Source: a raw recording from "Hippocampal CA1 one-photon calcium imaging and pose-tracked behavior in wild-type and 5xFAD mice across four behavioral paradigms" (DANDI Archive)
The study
201 miniscope sessions from 47 mice in open-field and contextual fear tasks, collected for asking how CA1 cells represent place, movement, objects and context across days, genotypes and treatments.

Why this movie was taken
It is one routine recording, not chosen for its content. Wild-type female H06, 7 months old, moves freely in a round 98 cm arena with black floor stripes, first of two sessions. GCaMP6s in dorsal CA1 brightens as calcium rises; it is imaged through a GRIN lens. Left: fluorescence, fixed contrast. Right: local dF/F above each pixel's 30th percentile, diffuse background removed (black 0, white +10.7%), so field-wide changes show only on the left. The clip lasts 59.43 s from 225 s into the session: 178 frames, about 0.33 s apart, each averaging 10 raw frames, so fast events are blurred. Pixels are 2.53 µm. Rigid motion correction was applied; compression leaves blocky texture. Behaviour was scored from a separate video: speed 4-13 cm/s at about 2-14 s and 12 cm/s at 36-38 s, otherwise about 1-3; centre zone 6.8-10.3 s, otherwise by the wall; rearing 2.8-3.6, 5.4-6.3 and 50.4-52.4 s; motionless 50.4-51.4 s (overlapping the last rearing score).

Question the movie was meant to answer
Which places in the field change in calcium signal, when, and does this relate to the mouse's movement, position or rearing?

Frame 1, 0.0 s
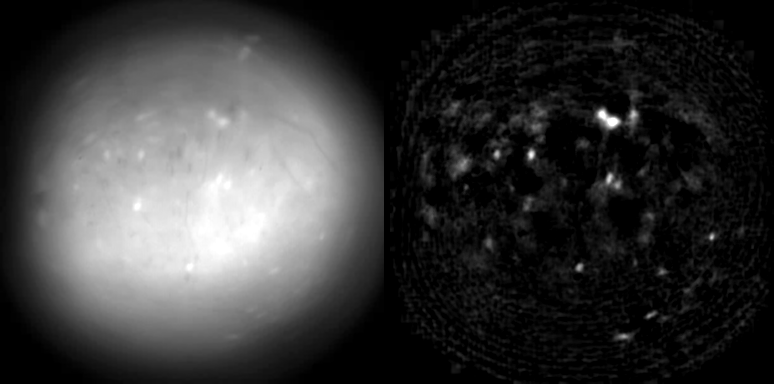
The tissue is dorsal CA1, where pyramidal cells lie in a thin sheet among interneurons, dendrites and axons. A pyramidal cell takes input from CA3 and entorhinal cortex. When it fires a burst, calcium enters through voltage-gated channels and binds GCaMP6s, whose fluorescence rises quickly and fades over a second or more, so each flash outlasts its spikes. In other work, many of these cells fire in particular places, mostly during running, and only a small fraction are active at once. The recording asks whether such activity here follows running, position or rearing.

At the start the mouse is moving slowly by the wall, and CA1 is sparsely active. Two adjoining spots, probably neighbouring somata, are far above their baselines, while a few isolated cells and a central pair are moderately raised. Some may be fading from bursts before the clip; one frame cannot show the direction. Resting brightness is a poor guide: a conspicuous raw-fluorescence cell left of centre is barely above its own baseline. Hazier patches are probably out-of-focus cells or neuropil. The broad raw glow mixes indicator fluorescence from many depths, crossed by thin dark lines that are probably blood vessels absorbing light.

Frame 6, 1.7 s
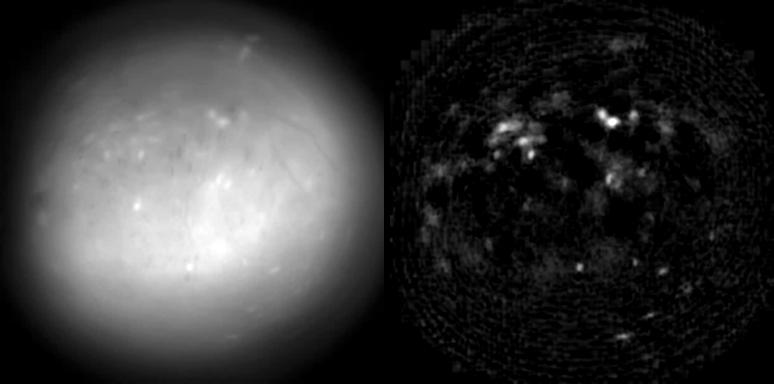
A local group of CA1 cells or processes is becoming active while several cells that were raised at the start lose calcium. Left of the bright pair, a hazy patch starts to rise by about 0.7 s and strengthens until 1.3 s. A second patch just beside it follows by 1.3-1.7 s, and the raw fluorescence also rises there. A climb lasting about a second suggests repeated spiking, with GCaMP6s summing successive calcium entries, rather than one brief burst. The blurred, elongated shapes probably mix several out-of-focus somata with dendrites or axons, perhaps sharing input, so cells cannot be counted. A small focus shift is possible, but nearby spots fading at the same time argue against a simple one.

The bright pair loses about a fifth of its rise in raw fluorescence, a pace that fits slow decay slowed by some continued firing, whereas an isolated cell near the right edge almost returns to baseline. The mouse is still slow, so this rise precedes the scored faster movement and rearing; one coincidence cannot show that it is preparatory.

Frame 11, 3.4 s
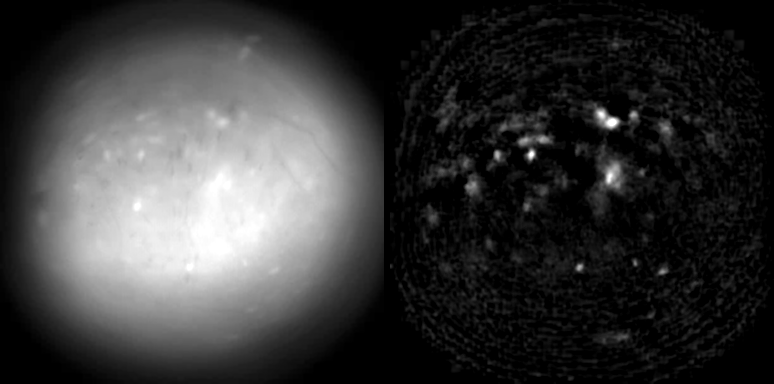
Activity in CA1 is passing from the patch that had just risen to other nearby sources. The upper patch left of the bright pair fades gradually from 1.7 to 3.4 s, at a pace consistent with firing having largely stopped and GCaMP6s releasing calcium. The elongated patch beside it fades less, while two compact spots just below, probably somata, strengthen by 2.4-2.7 s and stay raised. The central source climbs from about 2.4 s with a halo, probably out-of-focus neurites or neighbouring cells, and a fainter patch farther left appears at 3.0-3.4 s. Such staggered timing points to separate sources rather than one shared focus shift.

These changes fall as the mouse speeds up and then rears (from 2.8 s). The central rise starts before the rearing score, so rearing alone does not explain its onset; movement or location might. The broad raw glow also rises by about 4% across the whole field between 2.0 and 3.4 s, which could be neuropil calcium, blood volume or tissue movement. The bright pair stays high throughout, suggesting renewed firing, because decay alone should have dimmed it.

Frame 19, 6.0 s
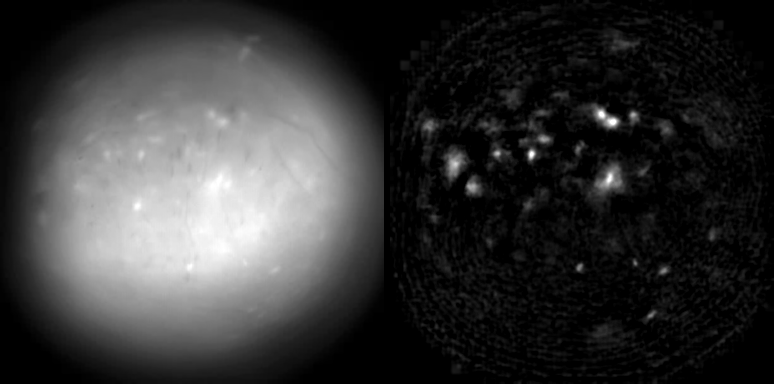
CA1 activity is still being handed from one source to another, now mostly on the left side of the field. The faint patch that appeared there near 3.0-3.4 s strengthens until about 4.7 s and then eases. Its upper neighbour becomes visible around 4.4-4.7 s, climbs through 5.0-5.7 s and outshines it by 6.0 s. Another patch above the elongated one comes on by 4.4 s and fades over the next second or so, consistent with a shorter spell of firing. The soft outlines suggest out-of-focus cells with surrounding neurites.

The mouse covers ground here, so staggered cells could be responding to successive locations, but a single pass cannot separate place from speed. The upper neighbour turns on between the two scored rears, so rearing does not explain its onset. The central source stays raised through both rears and the interval between, again not tracking rearing. The broad raw glow drops about 4% near 3.7 s, rises 5% to a peak at 4.7 s between the rears, then falls again by 6.0 s, so it follows neither rearing nor the still-rising speed. The bright pair finally dims slightly by 5.7-6.0 s, probably as its firing slackens.

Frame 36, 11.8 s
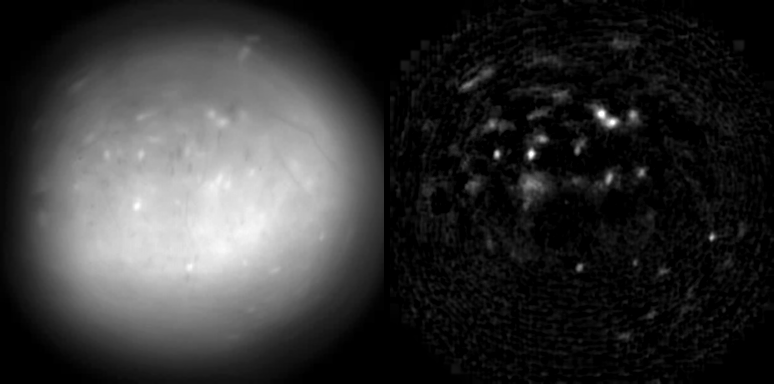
Different CA1 sources become active as the mouse crosses the centre and returns toward the wall, while the earlier left-hand pair winds down. The upper member of that pair fades mostly by 8.1 s, whereas its lower neighbour lingers past 10.7 s, so their firing probably ended at different times. Near the upper-left lens edge, two adjoining elongated sources, one compact and bright and one just outward, appear together between 8.4 and 8.7 s. The brighter one then fades over about three seconds, like a burst followed by slow GCaMP6s decay. Lens-edge distortion may stretch the cells, and fainter streaks nearby leave some tissue movement possible.

The patch that rose first in the clip, when the mouse was slow by the wall, brightens again from about 8.4 s in the centre, so its source, or a close neighbour, is not confined to one zone or speed. A broad, soft patch, probably deeper cells or neuropil, arises at about 10.4 s, just at the exit from the centre. The central source meanwhile loses its halo and weakens. The new onsets fit position coding, but one crossing made while running cannot establish it. The bright pair stays high through both zones, so its slight dimming near 6 s was not a lasting decline.

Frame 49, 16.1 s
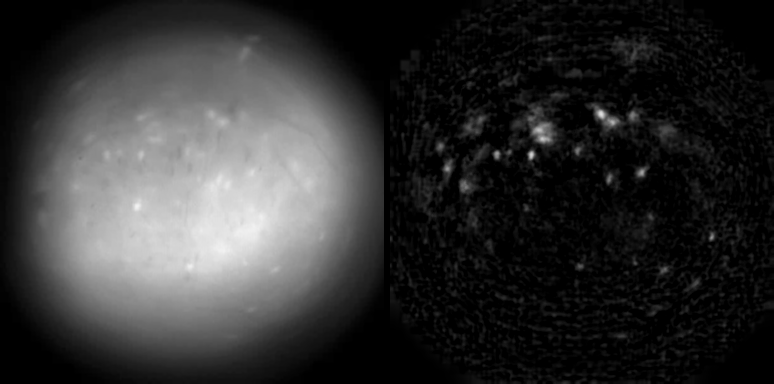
CA1 activity shifts again as the mouse, back near the wall, slows after about 14 s. The broad patch that arose around the centre exit fades by about 14.8 s, so that calcium rise was temporary. A left-hand source brightens between 12.4 and 13.1 s and then declines over three seconds. It lies about 19 µm from the earlier lower neighbour, roughly one soma's width, so it is probably an adjoining cell rather than the same one firing again. An elongated source above it stays strong later, to about 14.8 s, which argues for separate firing rather than a shared focus shift.

Left of the bright pair, a hazy cluster begins rising by about 14.1 s and is strongest at 16.1 s. It overlaps the elongated patch of the first seconds, perhaps sharing cells or neurites with it, but lies about 100 µm from the patch that rose first, which stays dark. The cluster rises as running ends, by the wall and with no rearing scored, so neither running nor rearing is needed; slowing or a new location could contribute. The bright pair dims by 16.1 s, its lower member most, so its two probable somata need not fire together.

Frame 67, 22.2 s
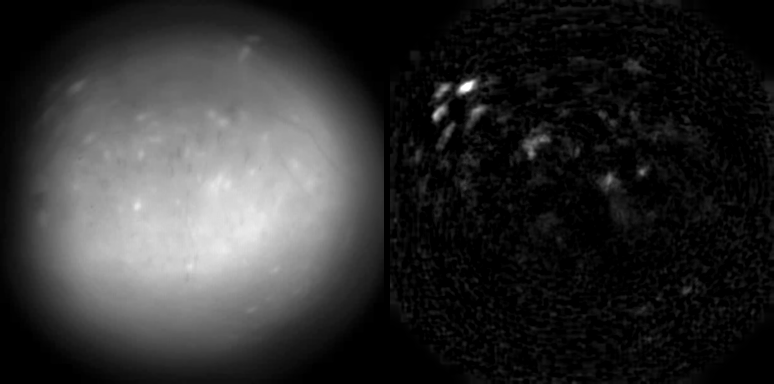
CA1 activity moves to a group of sources near the upper-left lens edge while the mouse stays slow by the wall, with no rearing scored, so neither running nor rearing is needed for these rises. An elongated source brightens by 17.1 s, peaks near 18.1 s and fades over several seconds. A more outward one is strong by 20.1 s, the source between them by 21.2 s, and a compact, very bright one just inward by 22.2 s, when raw fluorescence also rises there. This stagger suggests separate bursts, though edge distortion and residual tissue movement prevent a cell count. The compact source has the same place and outline as the brighter edge source that fired at 8.7 s, so probably the same cell has now fired both while running through the centre and while slow by the wall.

The hazy cluster left of the bright pair fades from 17 to 21 s, and the pair itself is almost at its baseline by 22.2 s. Two compact spots below the cluster also sink by then. Because several compact sources decline slowly together while a conspicuous resting cell nearby keeps its brightness, a slow tilt or focus change may add to falling calcium. The central source regains its halo from 21.2 s, now without running.

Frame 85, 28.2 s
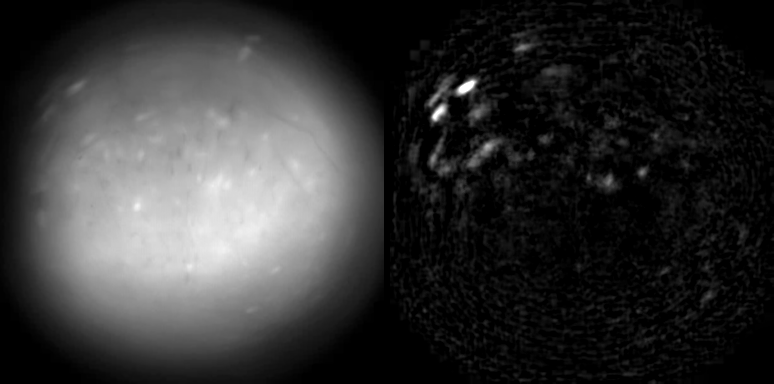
Neighbouring CA1 sources near the upper-left lens edge fire again at different times, so this region stays active without being synchronous. The compact source that was very bright at 22.2 s fades to a low level by 26.2 s, a decline consistent with GCaMP6s decay, then jumps by 27.2 s and stays bright. That abrupt return, also seen in raw fluorescence, suggests a new burst. Its outward neighbour instead peaks near 25.2 s, dips by 27.2 s and partly recovers. This opposed timing supports separate cells, although changing streaks leave some tissue movement or focus change possible.

Activity also spreads along the edge: an elongated source below strengthens by 26.2 s and then weakens, while a patch just inward persists and changes shape, probably a mix of out-of-focus cells. The central source dims by 25.2 s and recovers by 26.2-27.2 s. The broad raw glow climbs about 6% across the field between 26.9 and 28.2 s, so neuropil calcium, blood volume or focus can shift it in a slow mouse. The mouse stays by the wall with no rearing scored, so these repeats follow neither running nor rearing; a prolonged stay in one place could contribute.

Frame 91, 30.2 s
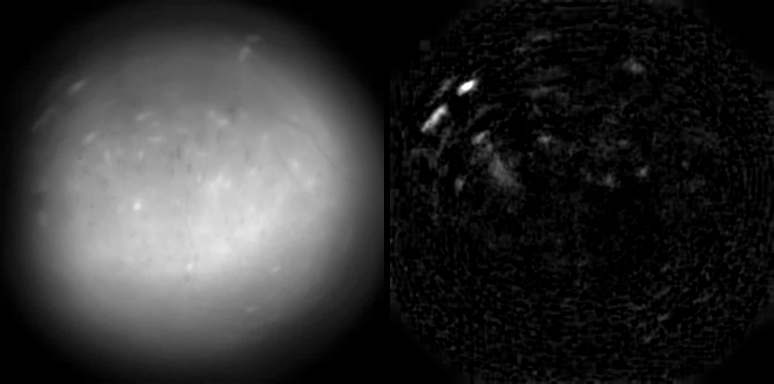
CA1 activity near the upper-left lens edge divides: some sources lose calcium slowly, others fall silent, and a new group starts further inward. The compact source that fired again at 27.2 s stays very bright in the processed view, whose scale tops out there, but its raw signal falls by about a quarter between 28.2 and 30.2 s. That is not far from the pace at which it faded after its 22 s burst, so slow GCaMP6s decay with little new spiking may explain it. Its outward neighbour brightens and lengthens outward by 28.9 s, then dims a little. A second adjoining cell or process may have joined it, though edge distortion with tissue movement could also stretch it.

The inward patch and the elongated source below it fade over about a second. As they do, a compact spot, perhaps a soma, rises by 28.9 s and weakens by 30.2 s, while a soft patch beside it appears and spreads into a band, probably out-of-focus cells or neurites. The broad raw glow peaks near 28.5 s and then dims by about 6%, which could reflect neuropil calcium, blood volume or focus. The mouse remains slow by the wall without scored rearing, so neither behaviour explains this turnover.

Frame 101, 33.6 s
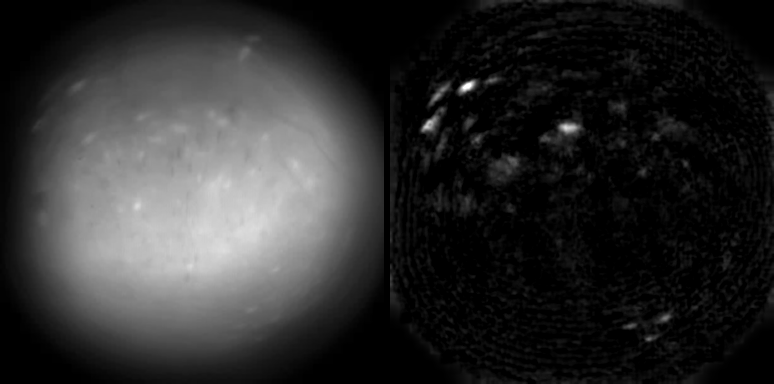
CA1 activity is no longer confined to the upper-left edge region, because a new source nearer the middle of the field fires strongly. It goes from near baseline at 31.2 s to bright by 31.9 s, with raw fluorescence rising too, then peaks around 32.6 s and eases only slightly. Such a fast onset and slow decline suit a burst, perhaps with some continued spiking. A fainter neighbour was already raised, so the two are probably separate cells.

The compact edge source remains bright, so its firing probably continues. The soft band inward of it draws into a rounder patch and persists, while the central source fades by 32.6 s.

At the opposite, lower-right lens edge, one spot appears by 31.9 s and others join it by 33.6 s. These may be newly active cells, but the streaked shapes, along with the outward neighbour's dimming and partial recovery, leave tissue movement possible. The mouse is still slow by the wall without rearing, and the main onset precedes the next scored run by about four seconds.

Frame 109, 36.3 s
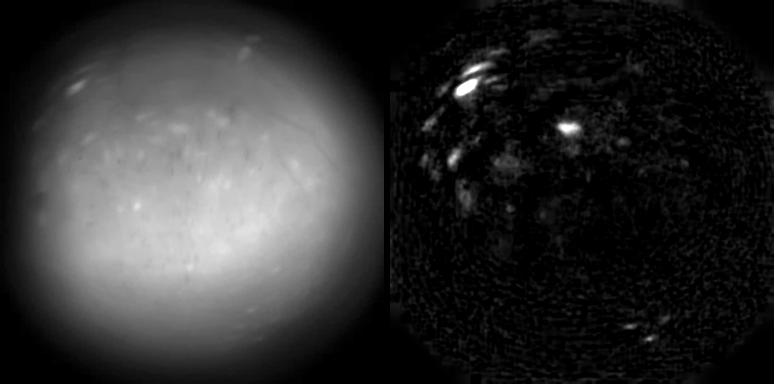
Several CA1 sources fire again almost together, unlike most of the staggered turnover seen so far. The compact edge source and the mid-field source both ease until 34.6 s, then brighten by 34.9 s. In raw fluorescence the edge source more than doubles its rise by 35.6-36.3 s, its largest yet, so a strong new burst has probably added calcium before the previous load cleared. A parallel elongated source just outward appears by 34.9 s, with a haze that mostly clears by 35.9 s, perhaps briefly active neurites or out-of-focus cells. These two neighbours match the two that rose together at 8.7 s in the centre, so they probably share input that is not tied to one place or speed. A second compact source lower along the edge follows by 35.3 s.

In other work, sharp-wave ripples recruit CA1 cells together during slow behaviour, but synchronous ensembles also form outside contralateral ripples, in running and immobile mice (PMC12517686), and these slow frames cannot identify either. The outermost edge sources fade meanwhile, which argues against a uniform brightness artefact but leaves a tilt or focus shift possible. The onset precedes the scored run at 36 s by about a second and no rearing is scored, so running did not trigger it; preparation for movement is only a guess.

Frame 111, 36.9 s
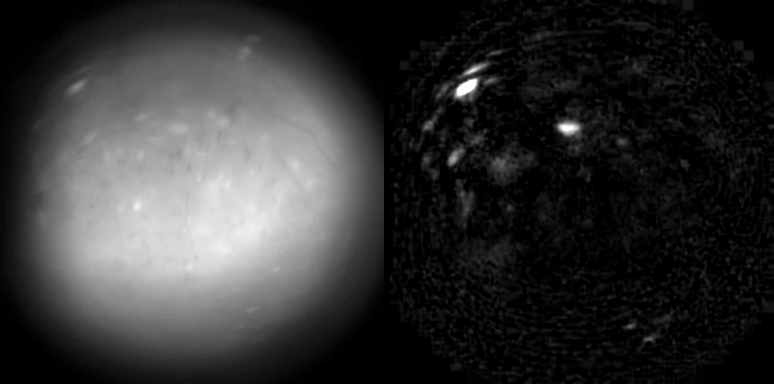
As the mouse runs along the wall, the broad CA1 glow brightens steadily, while few individual sources gain calcium. The raw signal rises across the whole field, by about 5-8% in every part between 36.3 and 36.9 s, and a soft patch inward of the left edge spreads. Running-related input to many dendrites and axons could raise neuropil calcium in this way, as locomotion can drive broad hippocampal activity in other work. Blood volume or a focus shift could also contribute, since the glow rose by a similar amount at 27-28 s without a run.

The compact edge source has passed its peak and begins to decline in raw fluorescence, and the mid-field source eases too, so both are losing calcium as the run begins rather than being driven by it. The second compact source lower along the edge dims within about half a second, as do the spots at the opposite edge. Running therefore does not raise all sources together, though movement could also explain some of this dimming.

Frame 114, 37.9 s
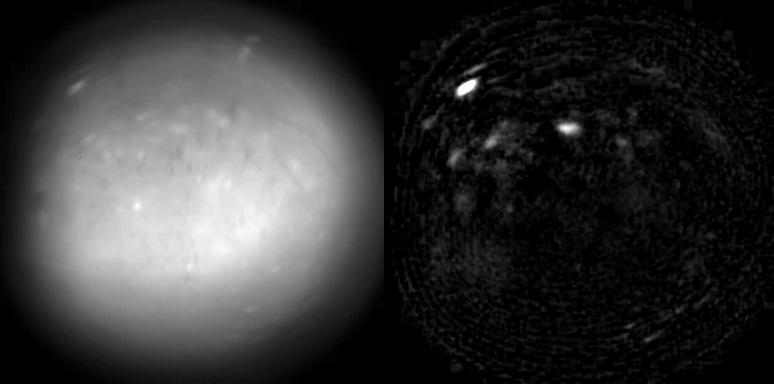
A small CA1 source becomes active during the run, inward of the upper-left lens edge, while the soft patch just beside it loses calcium. The source is faint at 37.3 s, distinct by 37.6 s and still raised at 37.9 s. It is probably a slightly out-of-focus cell with nearby neurites. Its onset fits either speed or a new position along the wall, which one short run cannot separate. The neighbouring patch thins over the same second, so its rise was brief; a small tissue shift could contribute to this exchange.

The broad raw glow keeps climbing to 37.9 s, by then about 15% above its level just before the run, which supports a sustained change rather than a single-frame fluctuation. Neuropil calcium, blood volume and focus still cannot be told apart. The compact edge source still saturates the processed view, but in raw fluorescence it loses about an eighth of its rise within this second, and the mid-field source dims too, so both are more likely clearing calcium than firing through the run. The parallel source outward of the first also dims.

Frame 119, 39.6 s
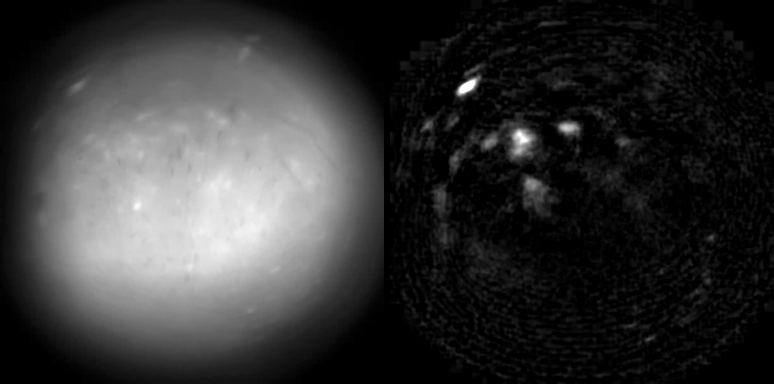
Two neighbouring CA1 groups become active just as the run ends, left of and below the mid-field source. The lower one is a faint haze at 38.3 s, grows until 39.3 s and then holds, its soft outline suggesting out-of-focus cells or neurites. It lies where the broad patch rose as the mouse left the centre at 10.4 s, so probably the same cells have fired near the end of one movement and in the middle of another. The upper group rises steeply from 38.6 to 39.3 s. By 39.6 s its core has two lobes within a halo, probably adjoining somata or a soma with its processes. The lower group is ahead by less than a frame, so the two may be driven together. Because GCaMP6s lags spikes, firing may have begun in the run's last moments; arrival at a new position or stopping could explain both.

The broad raw glow keeps climbing to a peak at 38.6 s, about 19% above its level before the run, then falls by 39.3 s. This fits a running-linked signal outlasting the run, though blood volume or focus remains possible. The mid-field source and the compact edge source each lose about a fifth of their raw rise, consistent with calcium decay after their earlier bursts.

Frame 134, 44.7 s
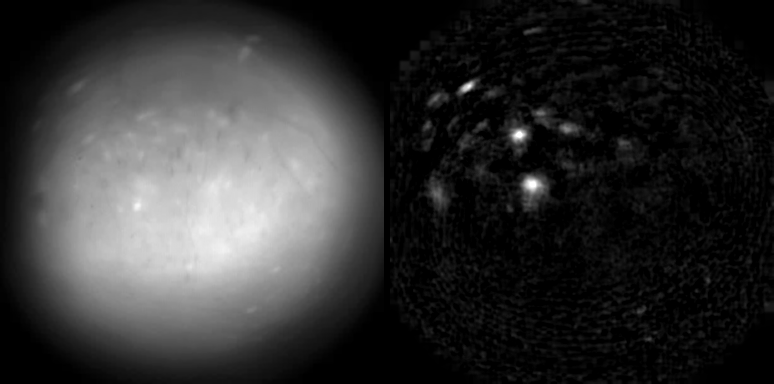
The two CA1 groups that lit up as the run ended become active a second time, with the mouse now slow by the wall and not rearing, so neither running nor the act of stopping is needed to drive them. Both first ease, consistent with GCaMP6s decay. The lower group then jumps between 41.6 and 42.6 s and is brightest near 43.0 s, while the upper group gains a compact core by 43.0 s that peaks near 43.6 s. The lower group now leads by about a second, perhaps through shared input reaching them in sequence. At the centre exit, however, the lower site rose without the upper, so the order is not fixed.

Each core lies where its group was already active and is probably a soma firing a new burst. The surrounding haze shrinks as the cores stay bright, suggesting that neighbouring cells or neurites clear their calcium sooner, although sharper focus could contribute. The broad raw glow rises about 7% from 41.0 to 42.0 s, again in a slow mouse. The compact edge source falls steadily, losing about half of its raw rise between 39.6 and 44.7 s, so its last strong burst was probably the one before the run and its calcium has been clearing since.

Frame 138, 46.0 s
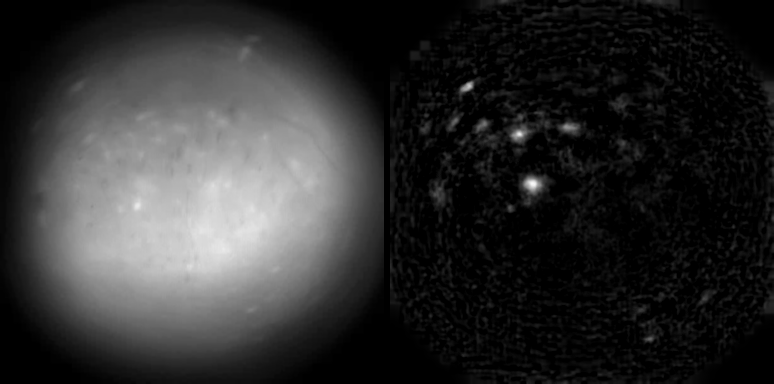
CA1 is mostly losing calcium over this second, and the two cores that fired last do so at different rates. The upper core loses about a third of its raw rise from 44.7 to 46.0 s, consistent with GCaMP6s decay after its spiking slackened. The lower core loses only about an eighth although it peaked earlier, so it has probably kept firing or carried a larger calcium load. The halo below it shrinks by 46.0 s, which fits neighbouring cells or neurites clearing their calcium, and the broad raw glow falls by about 5%.

Near the upper-left lens edge, the compact source continues its slow decline and its outward neighbour nearly disappears by 45.3 s. Further inward, a small patch strengthens modestly by 45.3 s and an elongated one beside it by 45.7 s. These may be weak new bursts, but such exchange among streaked sources could also come from slight tissue movement. The mouse stays slow by the wall without rearing, so no scored behavioural change accompanies the differing declines.

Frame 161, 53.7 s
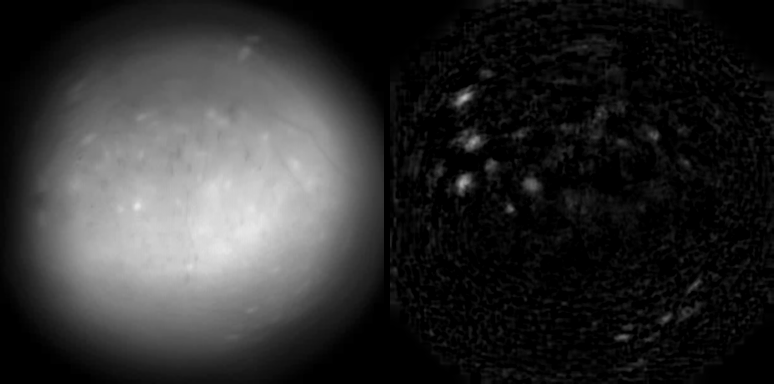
CA1 activity moves to a cluster on the left of the field, most of it before the mouse rears. Several hazy patches and a more compact source nearer the lower core switch on almost together between 48.4 and 48.7 s, about 1.7 s before rearing is scored, so rearing did not start them. Their close onsets suggest shared input, but they then diverge: the compact source peaks near 49.2 s and fades. A further hazy source, about 20 µm inward of one early patch and probably a neighbour, turns on between 50.0 and 50.7 s, just as the rear and the motionless second begin, peaks near 52 s and eases by 53.7 s. Posture, head position or stillness could contribute, but it lies where a source rose at 13 s during running without rearing, so it is not specific to rearing.

After the rear, two sources nearer the upper-left edge brighten between 52.4 and 53.7 s. The upper one lies nearly 30 µm inward of the old compact edge source, which had faded, so it is probably a neighbour; tissue movement is also possible. The lower core dims over many seconds, too slowly for GCaMP6s decay alone, so some spiking probably continued.

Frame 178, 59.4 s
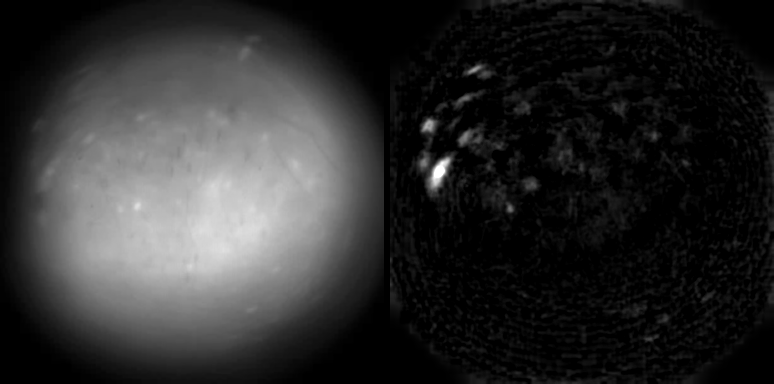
CA1 activity moves outward to the left lens edge in the final seconds, while the mouse stays slow by the wall with no rearing scored. The hazy source of the rear and the two raised after it fade by 56.4 s, consistent with GCaMP6s decay. A patch about 20 µm outward of the lower of those two brightens by 57.4 s with a softer companion, probably neighbouring cells firing. An elongated edge source turns on at 56.4 s, peaks near 57.1 s and wanes; it lies where the outward neighbour of the compact source fired at 8.7 and 34.9 s, now without that partner, so the two can fire apart. Two adjoining sources further down the edge also appear by 57.4 s; one becomes very bright by 59.4 s, in raw fluorescence too, suggesting a strong burst, though its outward stretch could include a neighbour or tissue movement. The clip ends before its decay.

Across this minute, sparse, shifting groups gain calcium during running, slowing and immobility, many onsets precede or lack rearing, and some sites are active both in the centre and by the wall. The broad glow rose most with the 36-38 s run, but smaller rises near 28 and 42 s came without one. Place coding remains possible, but establishing it would need repeated visits.

